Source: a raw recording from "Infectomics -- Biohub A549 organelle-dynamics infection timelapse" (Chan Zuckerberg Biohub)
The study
Live A549 human lung adenocarcinoma cells carrying fluorescent reporters are imaged over time in 3D on Mantis, a combined label-free and light-sheet microscope, to follow organelles during infection. With this marker, the experiment has 45 dengue fields in five wells (MOI 5) and 9 uninfected control fields in one well.

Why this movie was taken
It is one dengue field (MOI 5) from that collection, not chosen for what it shows. Left panel: fluorescence, green = SEC61B (endoplasmic reticulum), magenta = pAL40 (viral infection reporter). From general knowledge, not the record, sensors of this kind are anchored in the endoplasmic reticulum and move into the nucleus once the viral protease cuts them. Right panel: label-free phase of the same field, one plane, not recorded in frames 16-67 (black). 67 frames, 30 min apart, 3 to 36 h after infection, taking the archive's 'hours post perturbation' as the first frame; 0.227 µm per pixel. Fluorescence is a projection that may not span the whole cell depth, shown with fixed contrast and gamma 0.7; the brightest parts can saturate. Bleaching, drift and focus are uncorrected.

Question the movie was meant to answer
Do the distribution of the infection reporter, the endoplasmic reticulum and the shape of the cells change over this period, and if so when and in which cells?

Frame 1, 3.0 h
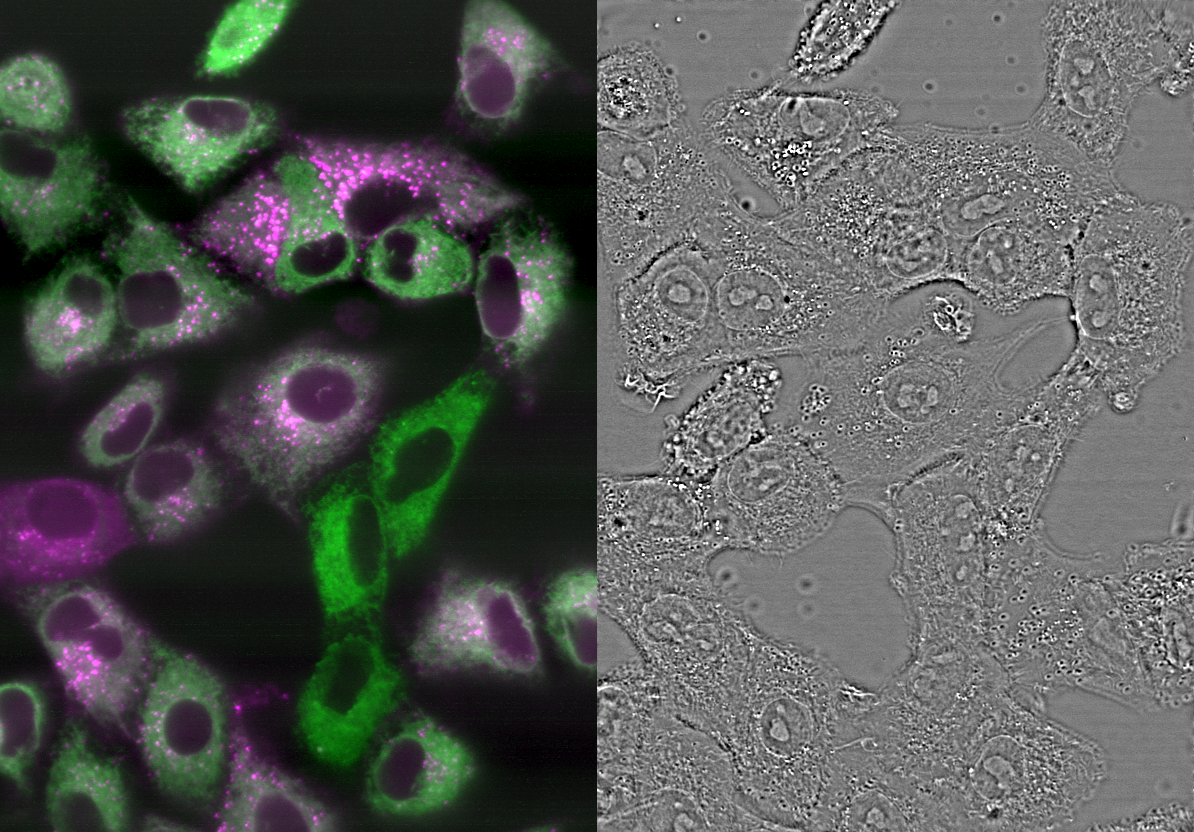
These A549 lung epithelial cells carry two reporters that share the endoplasmic reticulum (ER). SEC61B, part of the channel that feeds new proteins into the ER, outlines the nuclear envelope, dense perinuclear ER and a lacy network thinning toward the cell edges. Dengue virus depends on this organelle: its RNA genome is translated there into one polyprotein, which the viral NS2B-NS3 protease helps cut, and replication takes place in remodelled ER membranes. If pAL40 works as published ER-anchored sensors do, cleavage would free a fluorescent part that enters the nucleus [PMC9640912], so the movie tests when and in which cells that happens, and whether the ER and cell shape change with it.

At 3 h the cells look largely undisturbed. Most are spread and joined to neighbours, with prominent nucleoli in phase; a few are compact and refractile. A few nuclei, such as the lower-left one, are already lobed or creased, so this shape is part of the starting population. pAL40 is mostly cytoplasmic, overlapping the ER and gathering in bright perinuclear puncta, possibly lysosomes or reporter aggregates. Many nuclei already hold a weak haze; uninfected cells of the experiment show it too, so only a later rise would be informative. Expression varies: three neighbouring SEC61B-rich cells show almost no pAL40 and could be infected without reporting it, while one cell at the field's edge has diffuse pAL40 throughout and little SEC61B.

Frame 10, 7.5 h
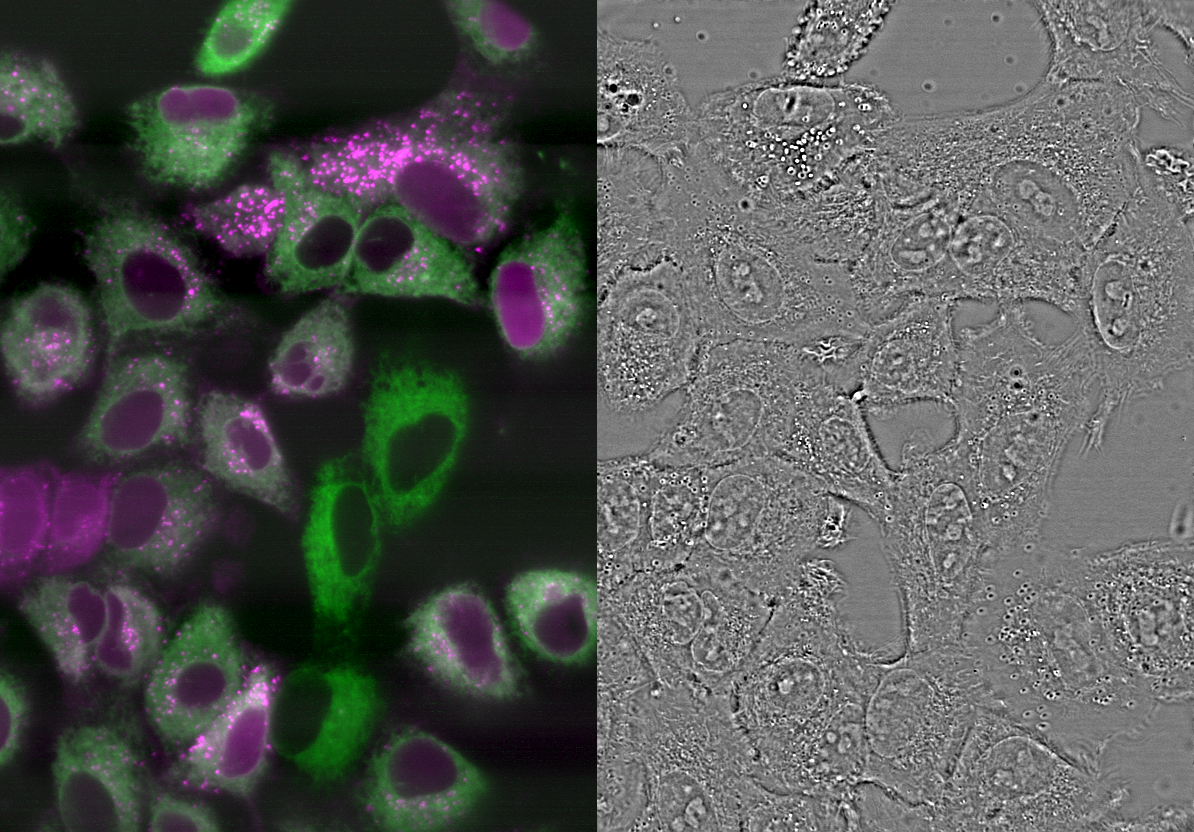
These cells are still cycling, and a few have begun to accumulate pAL40 in their nuclei. At least three divided: the edge cell with diffuse pAL40 rounded at 5 h and was two cells by 5.5 h, a lower-left cell rounded at 6 h and was two by 6.5 h, and a large central cell rounded at 7 h, with ER excluded from its chromosome plate, and was split by 7.5 h. Their daughters respread with re-formed, often lobed nuclei, so this rounding was mitosis, not cytopathic damage; the lower-left parent's nucleus was already lobed.

The right-hand cell is one clear candidate responder: its nucleus rose a little by 4 h, stayed near that level, and from 7 h climbs again until it matches the diffuse pAL40 of its cytoplasm at 7.5 h, without dividing. The puncta-rich cell's nucleus began among the darkest and has brightened about threefold since 3 h, and the upper-left nucleus starts to rise at 7 h. A rise at 7-7.5 h fits release by viral protease, since a similar sensor in dengue-infected U2OS cells began to move at about 8 h [PMC9640912]; the small step by 4 h is early for that and may be focus or baseline. Most nuclei keep only haze, and the SEC61B-rich cells stay nearly pAL40-negative. The ER shows no general reorganisation.

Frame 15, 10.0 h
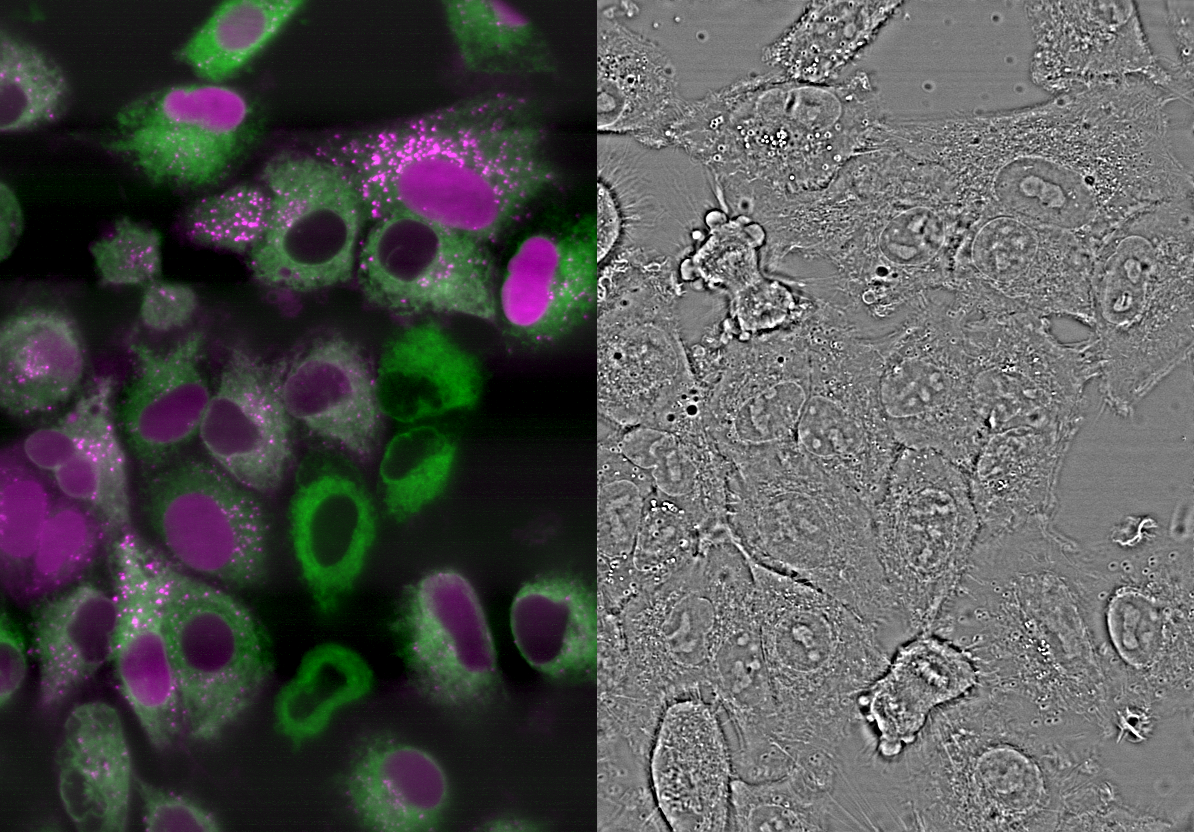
More cells are moving pAL40 into their nuclei, and the early responders have gone further. The right-hand cell's nucleus rises more than 2.5-fold from 7.5 h, most of it after 8.5 h, and is now the brightest, well above its fading cytoplasm. The nuclei of the upper-left cell and of the large puncta-rich cell also more than double, while a left-central and a lower-left nucleus gain more modestly. None of the three strongest divides in this interval, and bleaching could not produce a rise, so continuing release of pAL40, probably by viral protease, fits better. Uninfected fields of the same experiment show no such loading of nuclei, which makes background cleavage unlikely.

The two daughters of the large central cell that divided at 7-7.5 h separate and respread with only haze in their nuclei, so passing through mitosis does not by itself load pAL40 into the nucleus.

Proliferation continues. One SEC61B-rich cell contracts at 9 h, is two cells by 9.5 h, and its daughters show clear nuclear envelopes by 10 h. An upper-left cell and the lowest SEC61B-rich cell are now pinched at the waist and blebbing, consistent with cytokinesis rather than death. Outside dividing cells, the ER shows no clear reorganisation, even in responders.

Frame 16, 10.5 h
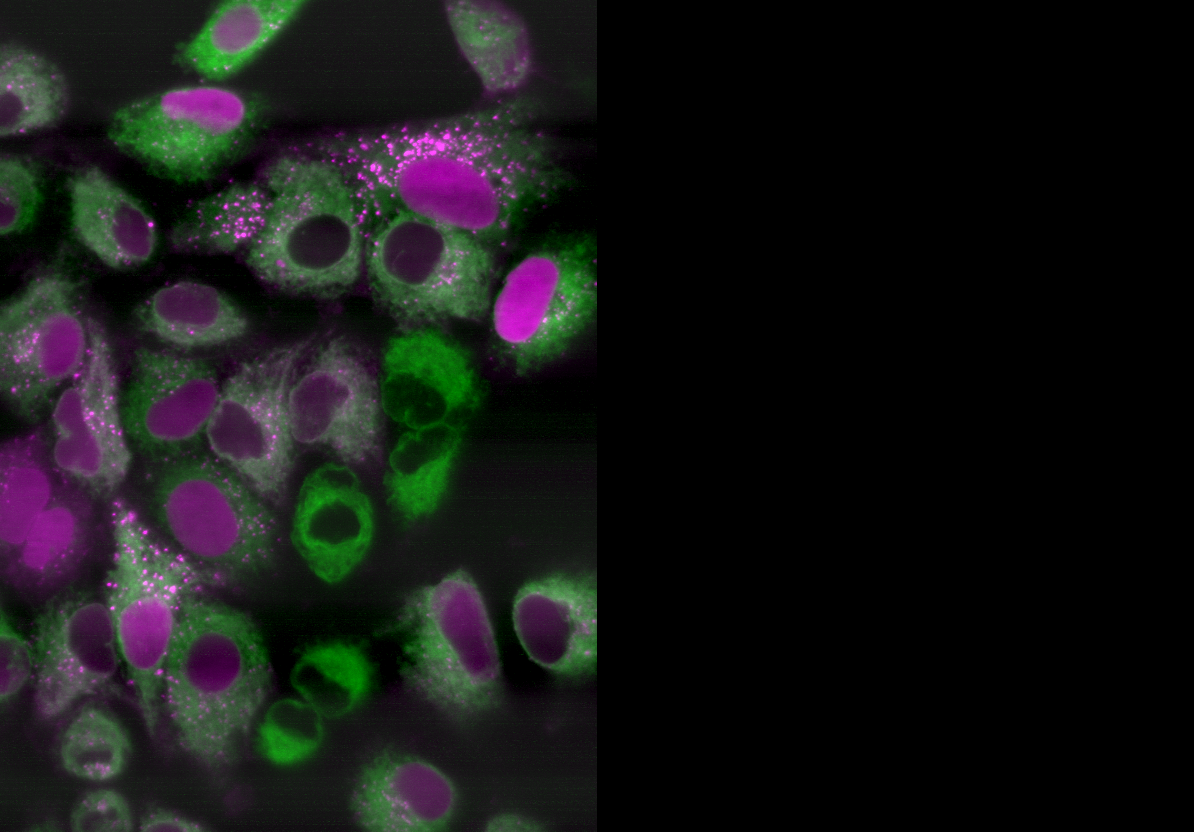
Division is finishing in several cells while nuclear pAL40 stays high in the responders. The lowest SEC61B-rich cell, pinched at 10 h, is now two rounded daughters with ER-bounded nuclei, confirming cytokinesis. Two separate cells with oval nuclei replace the pinched upper-left cell; both nuclei hold only modest pAL40. Near the lower-left edge, a tall, rounding cell has given way to two small round ones, probably another division. Telophase cells can re-form nuclei and begin to respread within 30 min, so these changes fit the ordinary interval. Phase recording stops here, so cell outlines must now be read from fluorescence alone.

The right-hand, upper-left and puncta-rich nuclei remain the strongest, and a cell at the left edge now shows a distinct pAL40-positive nucleus, though a focus change could contribute. The upper-right cell's formerly bright nucleus is no longer distinct, perhaps because its envelope has broken down for mitosis.

The central SEC61B-rich cell has become compact and rounded, with ER packed in a ring around a small, angular dark zone and a separate pocket at one end. This looks like mitosis, with the ER excluded from the chromosomes, more than a change in a resting nucleus.

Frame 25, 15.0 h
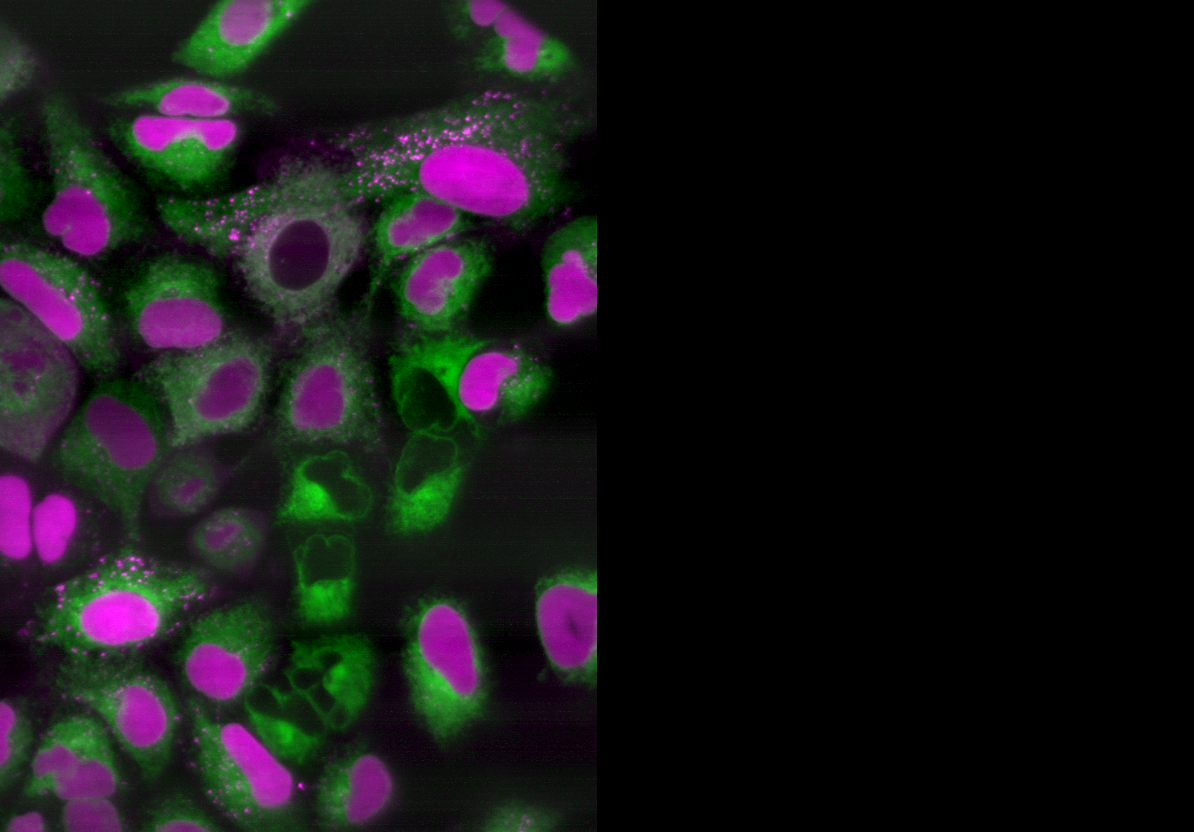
Most pAL40-expressing cells now concentrate the reporter in their nuclei while their cytoplasm loses it, so this looks like relocation of an existing pool, probably released by viral protease as replication builds. Loaded nuclei rise from about 6 at 9 h to 17 at 12 h and 22 at 15 h, a wave absent from uninfected fields. Non-dividing cells, such as the tall lower-right cell, fill steadily. The left-edge pair, still largely diffuse at 10.5 h, has sharply nuclear pAL40 by 12 h. The large cell tucked beside the puncta-rich cell, which has not divided so far, keeps a dark nucleus, so it is lagging or uninfected; the similar cell next to it does fill, divides by 14 h, and has pAL40-positive daughters at 15 h.

Responders still divide. The upper-left and right-hand cells enter mitosis around 13.5-14 h and spread pAL40 through the cell as the nuclear envelope opens; by 15 h their daughters have it back in their nuclei, as expected of a soluble, importable fragment. The upper-right cell is round at 11 h, with two bright nuclei by 12 h.

The central SEC61B-rich cell became two by 11 h. By 12 h these pAL40-negative cells hold ER to one side of large, lobed, SEC61B-bounded compartments, either misshapen nuclei or vacuoles; infection there is unknown.

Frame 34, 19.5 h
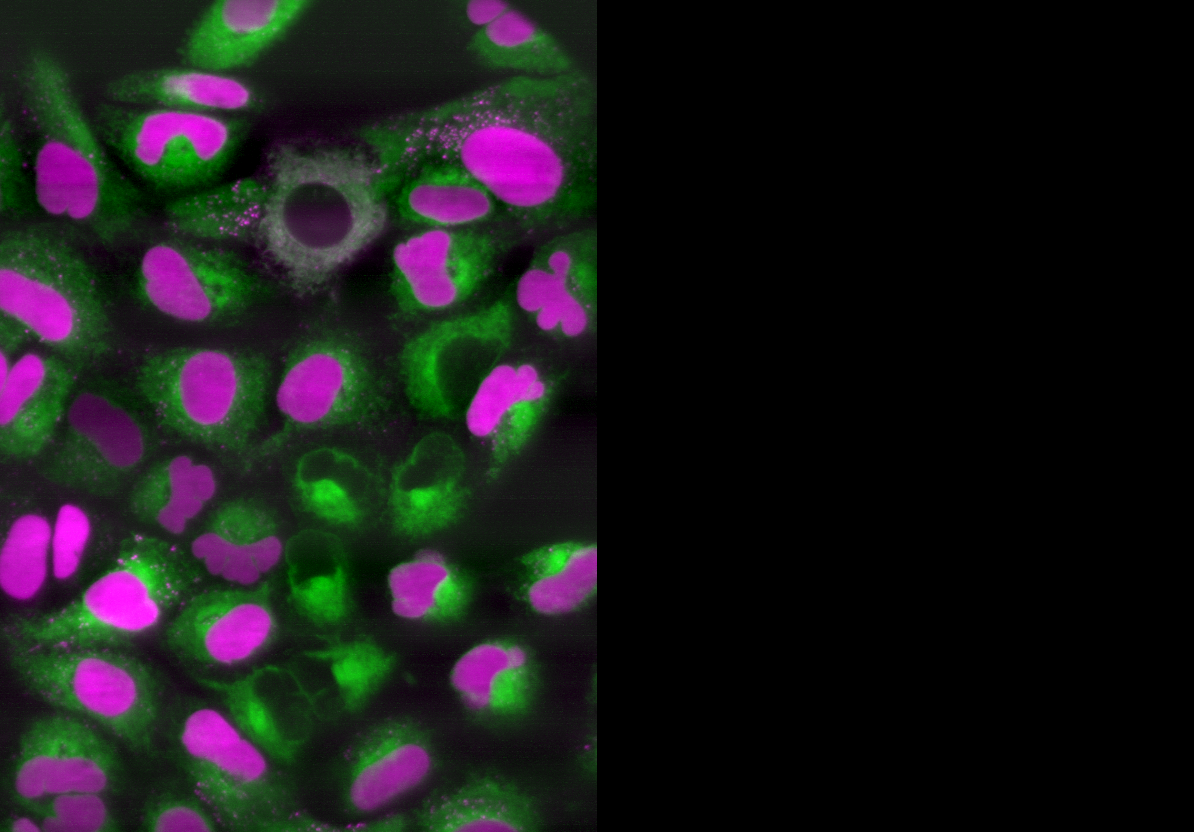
Nuclear pAL40 is now the norm among expressing cells, and the late responders are catching up. The paired central cells, born at 7.5 h and only moderately positive at 15 h, fill steadily while their ER-like cytoplasmic signal fades, as if protease, probably viral, is draining the tethered pool. The large cell beside the puncta-rich cell still keeps pAL40 out of its nucleus, where haze stays under half of the cytoplasmic level, much as in uninfected cells. Release is therefore not inevitable with time; this cell may be uninfected or replicating poorly. One left-central nucleus, modestly positive at 12 h, does not fill and is slowly fading instead.

Responders keep cycling. The tall lower-right cell rounds and spreads pAL40 by 16 h, and both daughters have it in their nuclei by 16.5 h, so import takes under 30 min. The rounded left-edge cell likewise gives pAL40-positive daughters.

Several daughters now have lobed nuclei with ER massed on one side, matching the SEC61B-rich cells. That makes their dark compartments more likely misshapen nuclei than vacuoles. Because pAL40-negative cells share this layout, and lobed nuclei are also common in uninfected fields, it is not clearly an infection effect. No cell visibly lyses.

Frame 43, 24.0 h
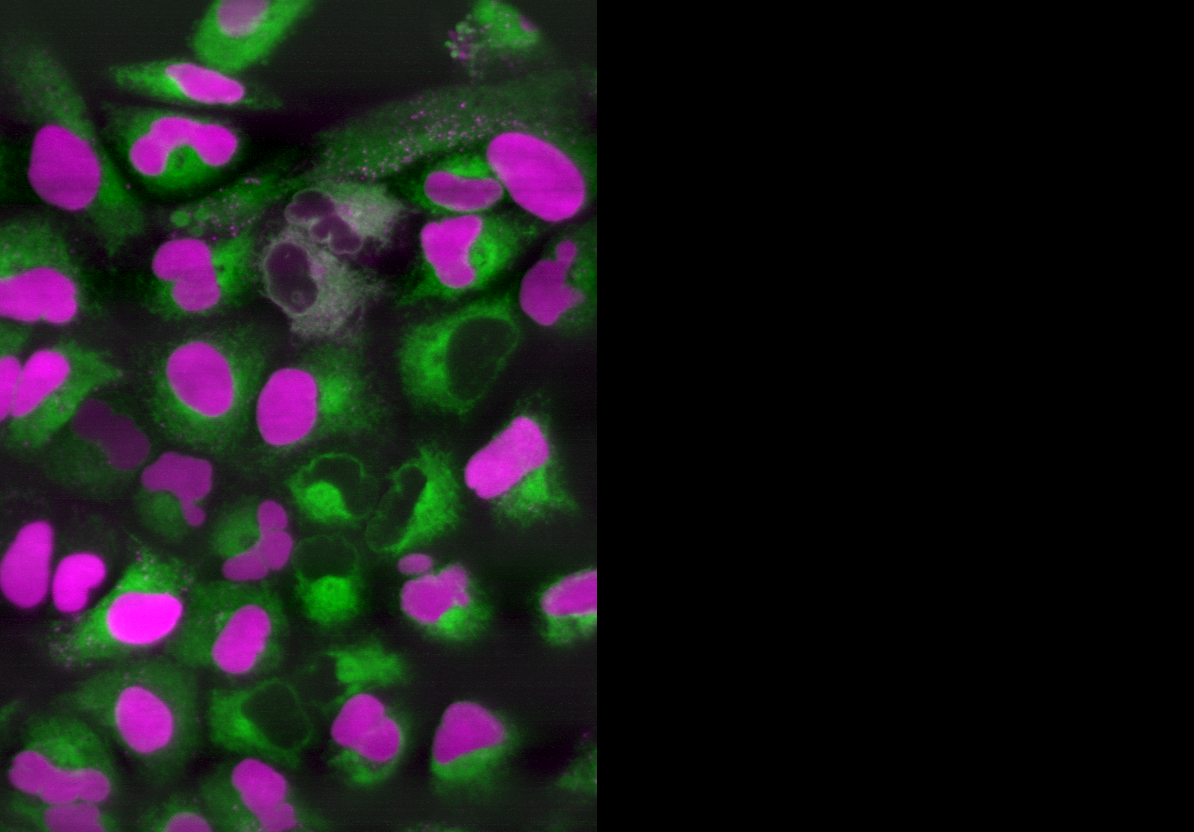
The relocation of pAL40 has largely plateaued: the number of loaded nuclei has changed little since about 18 h. Saturation could hide further rises only in the brightest nucleus or two, as most loaded nuclei lie below the ceiling. The weak left-central nucleus is not holding steady but keeps fading, to roughly half its 12 h level, as its cytoplasmic signal and ER also dim; loss of reporter or movement of the cell out of the imaged depth could explain it.

The large cell beside the puncta-rich cell is the telling exception. It divides between 20 and 21 h, and its respreading daughters, the central daughters from here on, still keep pAL40 in the cytoplasm, with only haze in their nuclei. Mitosis opened the nuclear envelope, yet the reporter did not stay with the nucleus afterwards, as expected if it remains uncleaved and membrane-tethered. These cells are probably uninfected or have little protease. Their new nuclei are lobed too, strengthening the view that lobing does not require pAL40 release.

No responder clearly divides in this interval, a possible slowing, but the sample is small. Lobed nuclei keep changing shape: one right-hand responder's nuclear lobe, on a thin neck at 23.5 h, looks detached at 24 h and may still be joined out of view. At the upper-right edge, a cell's ER and pAL40 break into granules from 23 h, possibly the first death; neighbours look intact.

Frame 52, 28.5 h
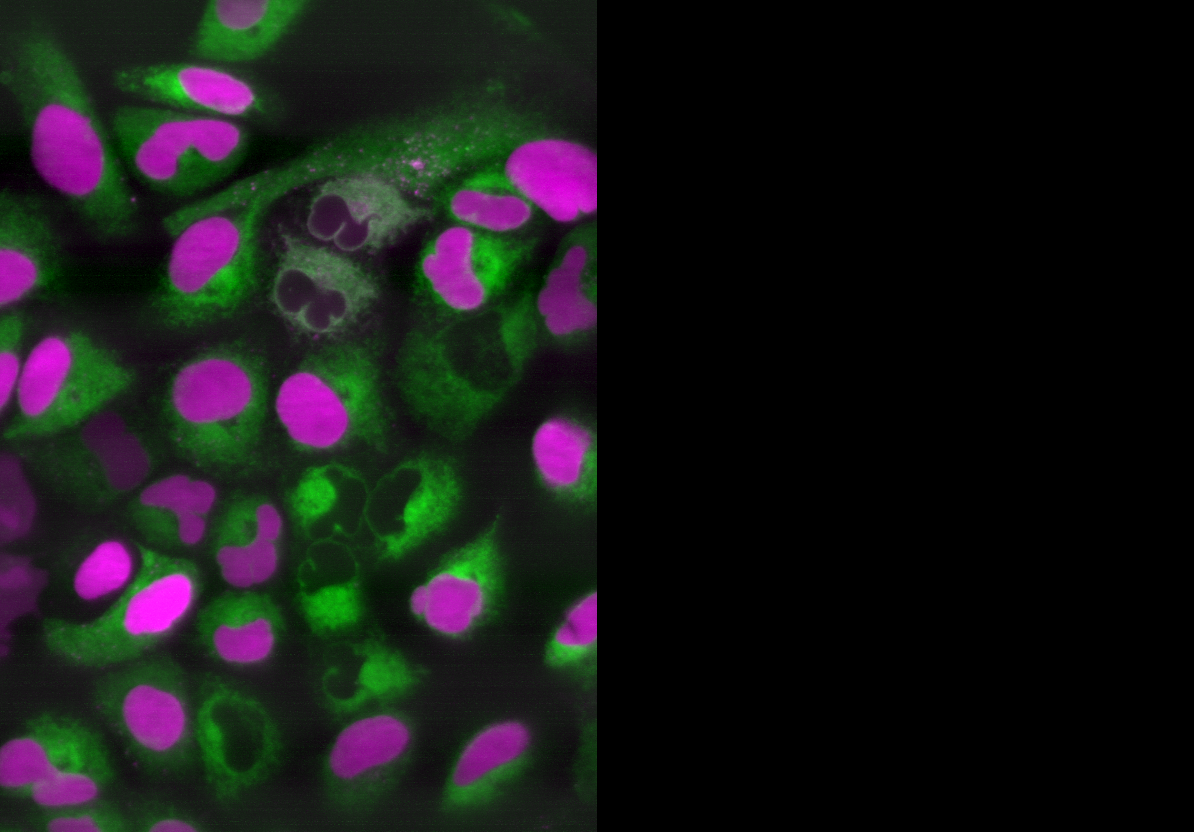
Most responders are holding their cleaved pAL40 pool in the nucleus, and at least one still seems able to divide. At the left edge, a brightly loaded nucleus is lost by 28 h as diffuse pAL40 fills a rounded cell. By 28.5 h two ragged-edged bodies lie there, probably blebbing daughters that have not yet re-imported the reporter, although death at the field edge is not excluded. If this is division, the slowing suggested earlier is not a complete arrest.

The central daughters still exclude pAL40 while their nuclei become more deeply lobed. Elsewhere, two lobed responder nuclei smooth into ovals, one by 25 h and another by 28.5 h, so lobing can reverse and is not steady damage. The right-hand cell's detached body rejoins by 25 h and a lobe protrudes again at 28 h, favouring a lobe over a micronucleus.

The granular upper-right cell shrinks to scattered remnants, strengthening the case for death. One SEC61B-rich cell's ER becomes dimmer and flatter, perhaps through spreading or focus; other cells show no shared ER collapse.

